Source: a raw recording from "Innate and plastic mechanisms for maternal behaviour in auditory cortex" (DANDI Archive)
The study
Pups away from the nest emit ultrasonic distress calls, and virgin females can learn to retrieve them while co-housed with a mother and litter. The authors imaged excitatory or inhibitory neurons in the auditory cortex of female mice during pure tones, pup calls and calls morphed in tempo, to ask how much sensitivity to calls is innate and how experience and oxytocin shape it.

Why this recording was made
It is one of many, a baseline from female C57BL/6 mouse NV58, pup-naive and not yet co-housed. Calls with changed intervals between syllables were played; sound times are not stored, so no brightening can be tied to a given call. One grey panel shows two-photon imaging in vivo of a calcium indicator (not named) in excitatory neurons; a cell brightens as calcium rises with firing. The clip is 59.14 s (232 frames, about 3.9 per second) from late in a 1220-frame recording. A 3-frame (0.8 s) running mean and slight smoothing blur fast events. Contrast is fixed; motion and bleaching are uncorrected; the scale is not recorded. It was not chosen for its content and may be uneventful.

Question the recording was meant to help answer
Do excitatory neurons of a naive female change in brightness while morphed pup calls are played, and if so which cells and when?

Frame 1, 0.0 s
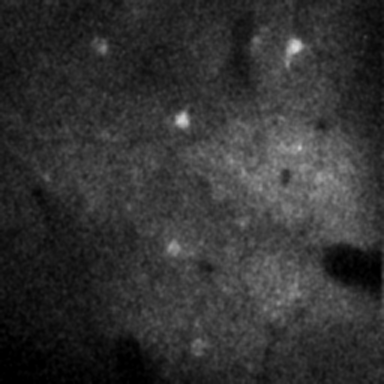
Excitatory neurons in this naive female's auditory cortex turn sound-evoked input into spikes. Spikes open voltage-gated calcium channels, and the calcium that enters brightens the indicator; in cortical neurons, calcium typically rises quickly and takes from a few hundred milliseconds to seconds to clear. Isolated single spikes often escape detection in population imaging, as shown with GCaMP6 in visual cortex (PMC8060029), so a clear rise usually means several spikes. The experiment asks which cells respond to pup calls with altered syllable intervals before the female has any experience with pups. In other work, mothers and experienced virgins, but not naive virgins, show time-locked cortical responses to calls (PMC13321355), and responses grow during co-housing (PMC8387235).

Only a handful of cell bodies stand out here. Two are strongly bright, one of them extending a short, tapering process, probably a proximal dendrite; several others are fainter. A single frame cannot separate recent firing from high resting calcium or heavy indicator expression, which can also fill a cell. Most of the remaining signal is a haze of neuropil, the intermingled dendrites and axons, densest in the patch beside the large dark oval. That oval is probably a blood vessel, which excludes the indicator; the smaller dark gaps may be capillaries or unlabelled cells, and the broad dark bands perhaps shadows of overlying vessels. This frame therefore gives a baseline: a cell that brightens and then fades against it would suggest activity.

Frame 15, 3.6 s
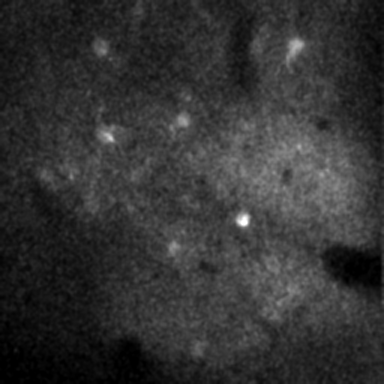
Individual excitatory neurons are now firing at different times, rather than the whole patch of cortex rising together. The cell near the edge of the dense neuropil, barely visible at first, brightens by 1.3–1.8 s, dims at 2.3 s, then climbs to become the brightest in the field by 3.6 s. That probably reflects two bouts of spiking, with the second adding calcium before the first had fully cleared. A second neuron, on the opposite side of the field, emerges only around 3.1 s and is still rising.

The bright central neuron fades steadily over the same seconds, so its initial brightness was at least partly a calcium transient being pumped out and buffered, not just heavy expression. The neuron with the process dims and partly recovers.

Vessel and gaps stay in place, arguing against large sideways movement, though faint new structures near the second neuron could reflect a slight focal shift as well as active dendrites. Calls or spontaneous activity could drive either rise.

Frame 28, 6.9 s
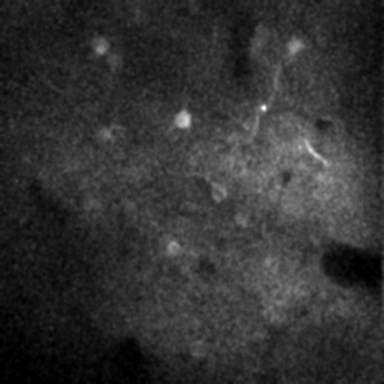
Activity passes to a different set of neurons: those that fired earlier clear their calcium while others, and their fine processes, load up. The neuron at the edge of the dense neuropil fades over about 3 s to near background, as expected when spiking stops and pumps and buffers remove calcium. The second neuron fades too, after holding until about 4.1 s. The central neuron, still dim at 5.1 s, then climbs to strong brightness by 6.9 s, so it has probably fired again.

From 5.9 s, a thin process with one intense spot and a curved segment within the neuropil light up, most likely dendrites or axons carrying calcium; their parent cells are not identifiable. Around 6.9 s another soma appears as a ring with a fine process, suggesting indicator excluded from its nucleus. The staggered onsets and steady vessel favour activity, but a small focal shift could contribute. A shared call or spontaneous firing remains possible.

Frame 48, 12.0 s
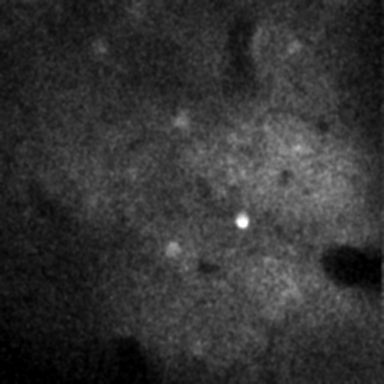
A single neuron at the edge of the dense neuropil fires hard at the end of this interval, while the rest of the field quiets. It stays faint through 11.3 s and by 12.0 s is by far the brightest soma. A rise within about 0.7 s suggests a burst of spikes opening many calcium channels at once. It occupies the place of the cell that peaked at 3.6 s, so it is almost certainly the same neuron firing in repeated bouts. No other soma rises with it, which argues against a field-wide focal shift and for sparse firing, although whether a call or spontaneous activity drove it remains open.

The ring-shaped neuron peaks near 7.4 s and then fades to background by 12.0 s, and the central neuron declines over 5 s, both consistent with calcium clearance after spiking. The two bright processes fade side by side over about 1.5 s: the thin line goes first, while its intense spot and remnants of the curved segment linger to about 8.2 s. Another, differently oriented, strengthens by 10.0 s and is weakening by 11.3 s. Gradual fading is what brief dendritic or axonal calcium signals would give, although the shared time course of the first two leaves a small focal shift possible.

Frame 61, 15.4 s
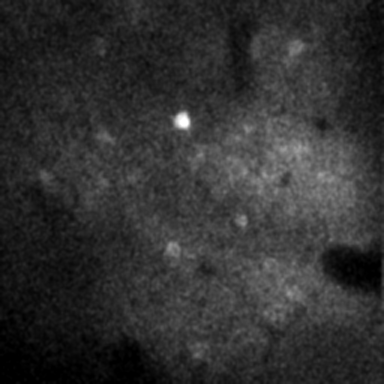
The central neuron, loaded at 0 s and again at 6.9 s, takes over the strongest firing, while the cell at the edge of the dense neuropil stops and clears its calcium. The central neuron is faint at 12.0 s, bright by 12.5 s and near the display's ceiling by 12.8–13.1 s, so it probably fired a burst within a second of its neighbour's. It stays bright to 15.4 s while the neighbour loses more than half its signal by 13.8 s; continued spiking or a larger calcium load that clears slowly could explain this.

Calcium also reveals the central cell's process, probably a dendrite, heading into the dense neuropil; at 12.5–13.1 s a faint line continues across it, perhaps the same branch. The long line is gone by 13.6–13.8 s although the soma stays bright. Thin branches have more membrane per volume and typically clear calcium faster, but a small focal shift could also hide it. The stalk shows again at 14.1–14.3 s as the soma swells in brightness, perhaps with renewed firing.

Two small spots brighten at 13.8–14.3 s, then fade. One lies where the second neuron rose at 3.6 s and is probably that soma firing weakly; the other could be a process or an out-of-focus soma. The staggered onsets neither establish nor exclude a call response.

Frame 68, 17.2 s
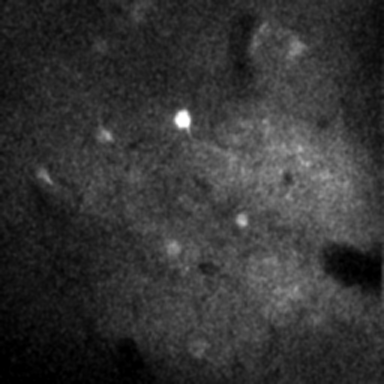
The brightest neuron fires again before clearing its previous calcium load, after a looser group of cells and processes has become active. Its soma dims by about a quarter to 16.6 s, then brightens strongly by 17.2 s as its stalk reappears with a faint line toward the dense neuropil. This is probably a new burst, with calcium also entering the dendrite, and it supports repeated firing over a single slow decay.

Two cells away from the large vessel brighten steeply together from about 16.1 to 16.6 s, just as thin segments light up around a dark gap in the neuropil. One is the second neuron of 3.6 s, flanking the brightest cell; the other, elongated along the tissue's edge, had already been climbing slowly since about 15.4 s. Those segments fade by 17.2 s. The small round soma that brightens from 16.6 s is the neuron at the edge of the dense neuropil, which burst at 3.6 and 12.0 s; it rises about 0.3 s ahead of the brightest cell.

Near-simultaneous onsets could reflect shared input, including a call. However, the ring-shaped soma near the centre loses its dark middle and a nearby dark gap sharpens, so a small focal shift probably contributes. The brightest neuron's later rise is less easily explained by the shift alone.

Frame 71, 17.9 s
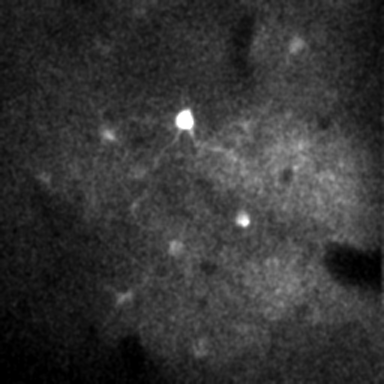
The brightest neuron keeps a high calcium load and now reveals more of its dendritic tree, so it has probably kept spiking, with spikes spreading back into its branches. The line toward the dense neuropil strengthens by 17.4 s, supporting its reading as this cell's dendrite. A second branch emerges then and by 17.9 s runs clearly away from the first; the pair could be basal dendrites of a pyramidal cell. The soma looks wider, but it is saturated, so its calcium rise can't be judged.

The small round soma near the field's centre brightens steadily to 17.9 s, suggesting further spiking. Of the pair that rose at 16.4 s, the elongated one fades while its partner stays bright, so they don't share one time course.

A small branched structure appears at 17.7–17.9 s, perhaps a soma or dendritic branch point. Several cells shift slightly together and a dark gap fades, so tissue movement, including in depth, may have exposed this structure and the second branch.

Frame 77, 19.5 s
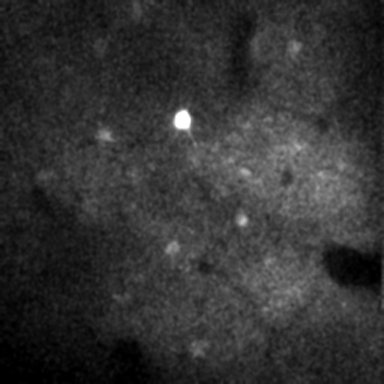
The neurons are mostly clearing calcium now, and the brightest cell's thin branches empty well before its soma. Its line into the dense neuropil and its second branch fade between 18.2 and 18.7 s, leaving only the proximal stalk. This fits a pause or slowing in spiking: thin dendrites clear first, while the soma keeps a large load. The soma is still saturated, so any decline there is hidden.

The small round soma near the centre dims steadily from 18.2 s, as expected after its spiking stops. The neuron flanking the brightest cell, away from the dense neuropil, holds until about 18.9 s and then weakens. The branched structure fades from 18.4 s and is almost gone by 19.5 s.

One small spot in the dense neuropil runs the other way, emerging at 18.9–19.2 s and persisting, perhaps an active dendrite or small soma. The cells drift slightly together and a dark gap at the tissue's edge sharpens, so a focal shift may contribute to the branches' loss and this spot.

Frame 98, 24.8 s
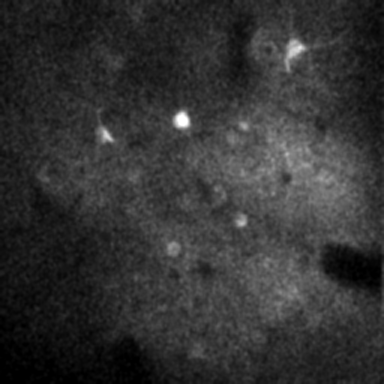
A neuron beside the dark vertical band now fires strongly, probably in a burst, and the brightest cell adds calcium at nearly the same time. The band neuron brightens only slightly by 24.1 s, then by 24.8 s is bright with processes on two sides, probably dendrites filling with calcium. The brightest cell's stalk fades by about 21.2 s and its saturated core shrinks until 23.6 s, so its decline is no longer fully hidden; then its soma brightens again by 24.6 s, probably with new spikes. The two rises overlap, so some shared input is possible. The flanking neuron is stronger by 20.2 s, dips near 21.8 s, recovers from 22.0 to 22.8 s and shows a thin process at 24.8 s. Its earlier start suggests it is not simply following the same input.

The small round soma sinks to background by 21.8 s and rebounds by 22.8 s. A streak in the dense neuropil at 21.0–22.3 s and an intense spot beside that soma at 21.2–22.5 s accompany the dip. A brief focal excursion could contribute to all of these, although the steady soma below the centre does not change. At 24.8 s faint rings show, so refocusing may also help expose the new branches, but the burst cell's rise far exceeds its neighbours' changes. A call-driven cause remains untestable.

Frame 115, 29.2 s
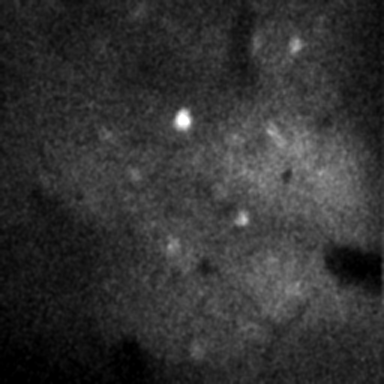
Two excitatory neurons, the brightest cell and the small round soma near the field's centre, fire together while the two active at 24.8 s clear their calcium. Both dip to about 26.1 s, rise together from 26.4 s and are strong by 26.9–27.1 s. The brightest cell's stalk and line toward the dense neuropil briefly return, as expected if spikes spread back into its dendrite. The ring-shaped soma barely changes, so a focal shift alone is unlikely. The same pair rose within about 0.3 s of each other near 17 s, hinting at shared input, though two coincidences are weak evidence and no call can be assigned.

The small soma fades after 27.1 s, while the brightest cell stays loaded and starts dimming by 29.2 s. The flanking neuron brightens a little further to 25.6 s and the cell beside the dark vertical band holds to about 25.3 s; both then decline over about 4 s, losing their thin branches before their somata.

A streak, probably a dendrite, appears in the dense neuropil at 28.4 s but is broad and blurred by 29.2 s, when several somata also smear, so tissue movement probably contributes.

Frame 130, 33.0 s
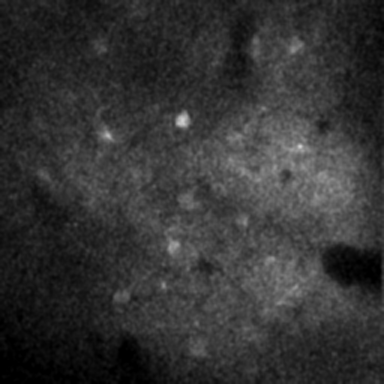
The two neurons that fired together near 27 s now clear their calcium while activity moves to other cells. The brightest cell falls out of saturation and keeps fading, its branches unlit, so its spiking has probably slowed or stopped. The small round soma dips at 29.4 s, is strong again by 30.2 s, then sinks almost to background. The steady soma below the centre dips and recovers with it as the tissue blurs, so movement explains part of this, perhaps with a few new spikes. A neuron far from the large vessel, bright at 6.1 s, rises again by 30.0 s.

A forked process in the dense neuropil and a thin one carrying an intense spot light up by 30.2–30.5 s, peak near 31.0 s and mostly fade by 31.7 s. They lie where the pair of 5.9 s lay, so the same dendrites or axons are probably active again. A ring-shaped soma sharpens at 31.2 s but most faint somata do not, so refocusing may contribute without explaining everything.

A soma-like structure away from the dense neuropil rises by 32.3 s, then dims. It occupies the place of the branched structure of 17.9 s, and the tissue moves at both times, so movement probably exposes it. The neuron flanking the brightest cell, active at 24.8 s, brightens by 33.0 s with a curved process, suggesting a new burst. These staggered onsets still cannot be tied to calls.

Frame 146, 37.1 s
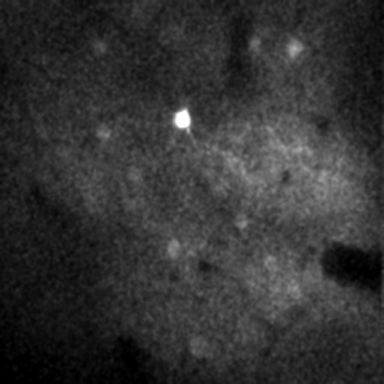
Activity passes from a loose group of four excitatory neurons back to the brightest cell, which now fires a new burst. Two neurons beside the dark vertical band brighten together from 33.0 s to a peak at 34.1 s, one lighting up a tapered dendrite. The flanking neuron continues the rise it began earlier, and a fainter soma between the brightest cell and the steady one below it peaks at 33.5 s. This resembles 24.8 s, when the flanking neuron also led a cell by the band, so shared input is possible, though no call can be assigned. All then clear calcium, the thin processes fading before the somata; the band's nearer neighbour fades faster than its partner.

The brightest cell does not join them. It changes little to 36.4 s, then saturates by 37.1 s as its stalk and a broken line into the dense neuropil reappear, supporting spike spread into its dendrite. The small round soma is only beginning to brighten at 37.1 s.

A straight segment in that neuropil emerges by 35.8 s, peaks near 36.4 s and largely fades by 37.1 s. It lies where the streak of 28.4 s lay and peaks before the cell's own line appears, so it is probably another neuron's process, lit a second time. Faint somata fade by 37.1 s, so a focal shift may contribute there, but hardly explains so strong a burst.

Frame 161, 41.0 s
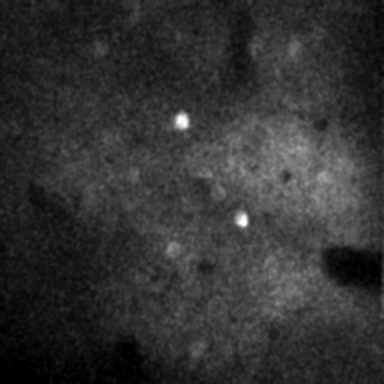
The small round soma near the field's centre fires in two steps, ending in a strong burst, while the brightest cell clears its calcium. Its signal climbs from near background at 37.1 s to a modest plateau by 37.6 s, holds to 38.9 s, then saturates by 39.7 s; by 41.0 s it has begun to fade. The first step starts within about half a second of the brightest cell's burst, as their rises did near 17 and 27 s, so shared input remains plausible. The strong burst comes about 2.5 s after that onset and probably has its own cause, though any small rise in the brightest cell would have been hidden by saturation. The brightest cell loses its line and then its stalk by 38.4 s, and its soma shrinks out of saturation later.

In the dense neuropil, a straight process lights up by 38.9 s, peaks near 39.4 s and is mostly faded by 40.5 s. It lies where the streak of 28.4 s and the segment of 36.4 s lay, so the same dendrite or axon is probably active again. The ring-shaped soma that fired near 7.4 s brightens after it, peaking at 40.5 s, while other faint somata change little. That suggests weak activity in this cell more than refocusing of the whole field. The small soma's burst far exceeds its neighbours' changes, so a focal shift alone is unlikely to explain it.

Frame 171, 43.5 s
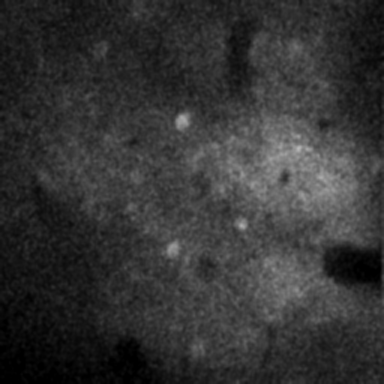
The two neurons that burst earlier are clearing calcium at different rates, while a separate process in the dense neuropil lights up briefly. The small round soma drops from saturation to a faint spot by 42.8 s and then levels off, suggesting its burst was short and its spiking largely stopped. The brightest cell, already fading, declines more gently and remains the brighter of the two at 43.5 s. A larger calcium load, more indicator buffering calcium or a few continuing spikes could explain the slower fall.

The process appears by 41.5 s as two aligned segments, stays bright through 42.2 s and is almost lost by 43.0 s. The segments share one time course, so they are probably one dendrite or axon dipping out of the imaging plane between them. Both bursting somata fade throughout, so it probably belongs to another neuron. Rings of faint somata appear and vanish at different moments, however, so a focal shift could also have exposed it.

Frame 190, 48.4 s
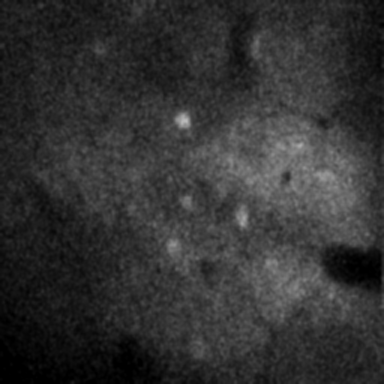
The excitatory neurons now fire weakly, with no burst as strong as those before 41 s, and mostly in turn. The small round soma near the field's centre nearly reaches background by 44.8 s, brightens by 45.8 s, dips to 47.4 s, then brightens again by 47.9 s, so it probably fired two small groups of spikes. The brightest cell fades until about 47 s, then brightens from 47.6 to 48.1 s with no branches lit, starting within about 0.3 s of the small soma's second rise. That near coincidence would fit occasional shared input to this pair, whereas the small soma's first rise has no counterpart in the brightest cell. The small soma becomes elongated only from 48.1 s, after it has brightened and as the tissue's fine texture blurs, so movement is a likelier cause than a calcium-filled dendrite.

The soma between the brightest cell and the steady one below it, last bright at 33.5 s, lights up by 46.9 s and has lost much of that rise by 48.4 s, suggesting a brief discharge. The elongated structure at the tissue's far edge glows from about 44 to 47 s and then fades, while a segment beside the dark vertical band emerges around 46 s.

The soma below the centre does not follow these changes, which argues against one field-wide focal shift. No response can be tied to a call.

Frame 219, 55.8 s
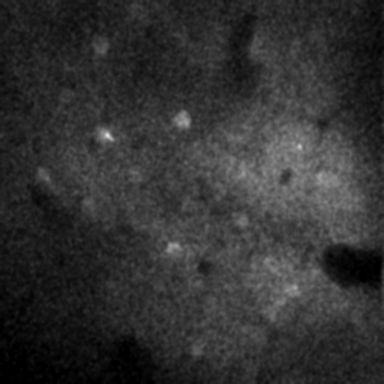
A loose group of excitatory neurons on the side away from the large vessel becomes active in close succession, after the small round soma fires one strong burst. That soma holds a low signal to 50.4 s, rises steeply to a peak at 51.2 s and clears to 53.0 s. It then brightens again to 53.8 s before fading, so it probably fired a smaller second burst, although the steady soma below the centre also dips at 53.3 s and recovers, so movement may exaggerate the rebound. Its nearby neighbour follows about half a second behind the main burst, peaking at 51.7 s, and fades.

The brightest cell loses calcium until 53.8 s, then recovers by 54.5 s. The neuron farthest from the vessel brightens first in the group, peaking at 54.0 s. The flanking neuron, barely visible at 53.3 s, shines by 54.5–54.8 s with a short process, probably a proximal dendrite. The elongated structure at the tissue's edge brightens with it, peaking at 55.0 s; these two also rose together near 16.4 s. The far neuron and the edge structure weaken by 55.8 s, while the flanking neuron stays bright.

Shared input, perhaps a call, could explain this, but the tissue's texture blurs near 53.5 s and recovers as the group appears, so refocusing probably contributes.

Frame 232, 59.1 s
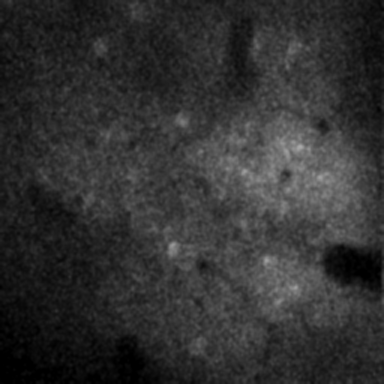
The loose group that fired near 54.5 s is now mostly clearing calcium, and the field ends quiet. The flanking neuron dims first at its short process, by 56.8 s, holds a low somatic signal to about 57.9 s, then sinks to near background by 59.1 s. This fits a burst that ended, with the thin branch emptying sooner. The brightest cell, nearer the dense neuropil, fades over the same seconds to about the lowest level it has shown, so its spiking has largely stopped. The structure at the tissue's edge is near background by about 57 s.

Two cells run against the trend. A small soma near that edge is absent at 57.3 s, brightens by 58.1 s and is nearly lost by 59.1 s, perhaps a few spikes, though a focal shift could also expose it briefly. The neuron beside the dark vertical band starts to brighten in the last half second. The soma below the centre keeps a steady signal throughout, without transients, so high resting fluorescence is likelier than sustained firing.

Across the clip, this naive female's neurons fired sparsely, mostly in turn and sometimes together; without sound times, no brightening can be called a response to pup calls.

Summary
Spikes in these excitatory neurons let calcium enter; the indicator brightens, then dims as calcium is cleared. Firing was sparse and moved among a few neurons, several firing repeatedly. At 0 s the central neuron and one beside the dark vertical band were loaded. The cell at the edge of the dense neuropil that peaked at 3.6 and 12.0 s is the "small round soma"; it fired again near 18, 27, 39.7 and 51.2 s. The brightest cell from 12.5 s is the central neuron of 0 and 6.9 s. It burst near 12.5, 17, 26.5 and 37 s, with smaller rises at 24.6, 48 and 55 s, each often before the last had cleared. The flanking neuron was active near 3.6, 16–26, 34 and 55 s; the band neuron burst near 25 and 34 s. By 59.1 s most were dim. The tissue returned to within about a pixel of its place and the neuropil's brightness held, so lasting sideways drift or bleaching does not explain the fading.

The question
Partly. Excitatory neurons of this naive female do change brightness, and the cells and times can be named. The central neuron is far brighter at 15.4, 24.8 and 41.0 s than at 59.1 s; the small round soma bursts at about 3.6, 12.0, 27, 39.7 and 51.2 s; the band and flanking neurons are strong at 24.8 and 34 s. Rises within about a second, unmatched by the steady soma below the centre, favour real calcium transients, although brief movement near 18, 29.5, 32, 48.4 and 53.5 s makes thin processes and faint cells less certain. Whether calls caused any of this is not answered: sound times are missing, spontaneous firing would look the same, and the same mouse shows similar scattered firing during pure tones. Quiet cells may also have fired undetected single spikes (PMC8060029). Nor can one clip show tempo preference or innate sensitivity.

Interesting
1. The central neuron held a high signal for over 15 s, while the small round soma cleared its 39.7 s burst within about 4 s. Renewed bursts explain much of this, but the central cell also cleared more slowly, with a decay time of about 2.2–2.4 s against 1.3–1.6 s in most of the small soma's events. Trailing spikes or stronger indicator buffering could cause that. The difference is fairly sure; its cause is not. Cell-attached recording during imaging would separate them.

2. The central neuron and small round soma began to rise within about half a second of each other near 17, 26.4, 37 and 47.6 s, and within about a second at 12 and 54 s. Shifting one trace against the other in time rarely gives so close a match, and the pair matches again in a second call recording of this field, but not during tones. Shared input is plausible; confidence is moderate, since the small soma also bursts alone at 3.6, 39.7 and 51.2 s. Sound times, and all 1220 frames, would show whether calls drive it.

3. Thin processes in the dense neuropil lit up repeatedly at the same places: one with an intense spot at 5.9 and 31 s, a straight one at 28.7, 36.4 and 39.4 s. Repeatedly active dendrites or axons fit, since most faint somata did not sharpen with them, but repeated depth shifts remain possible. Fast volumetric imaging with a calcium-insensitive label would decide.

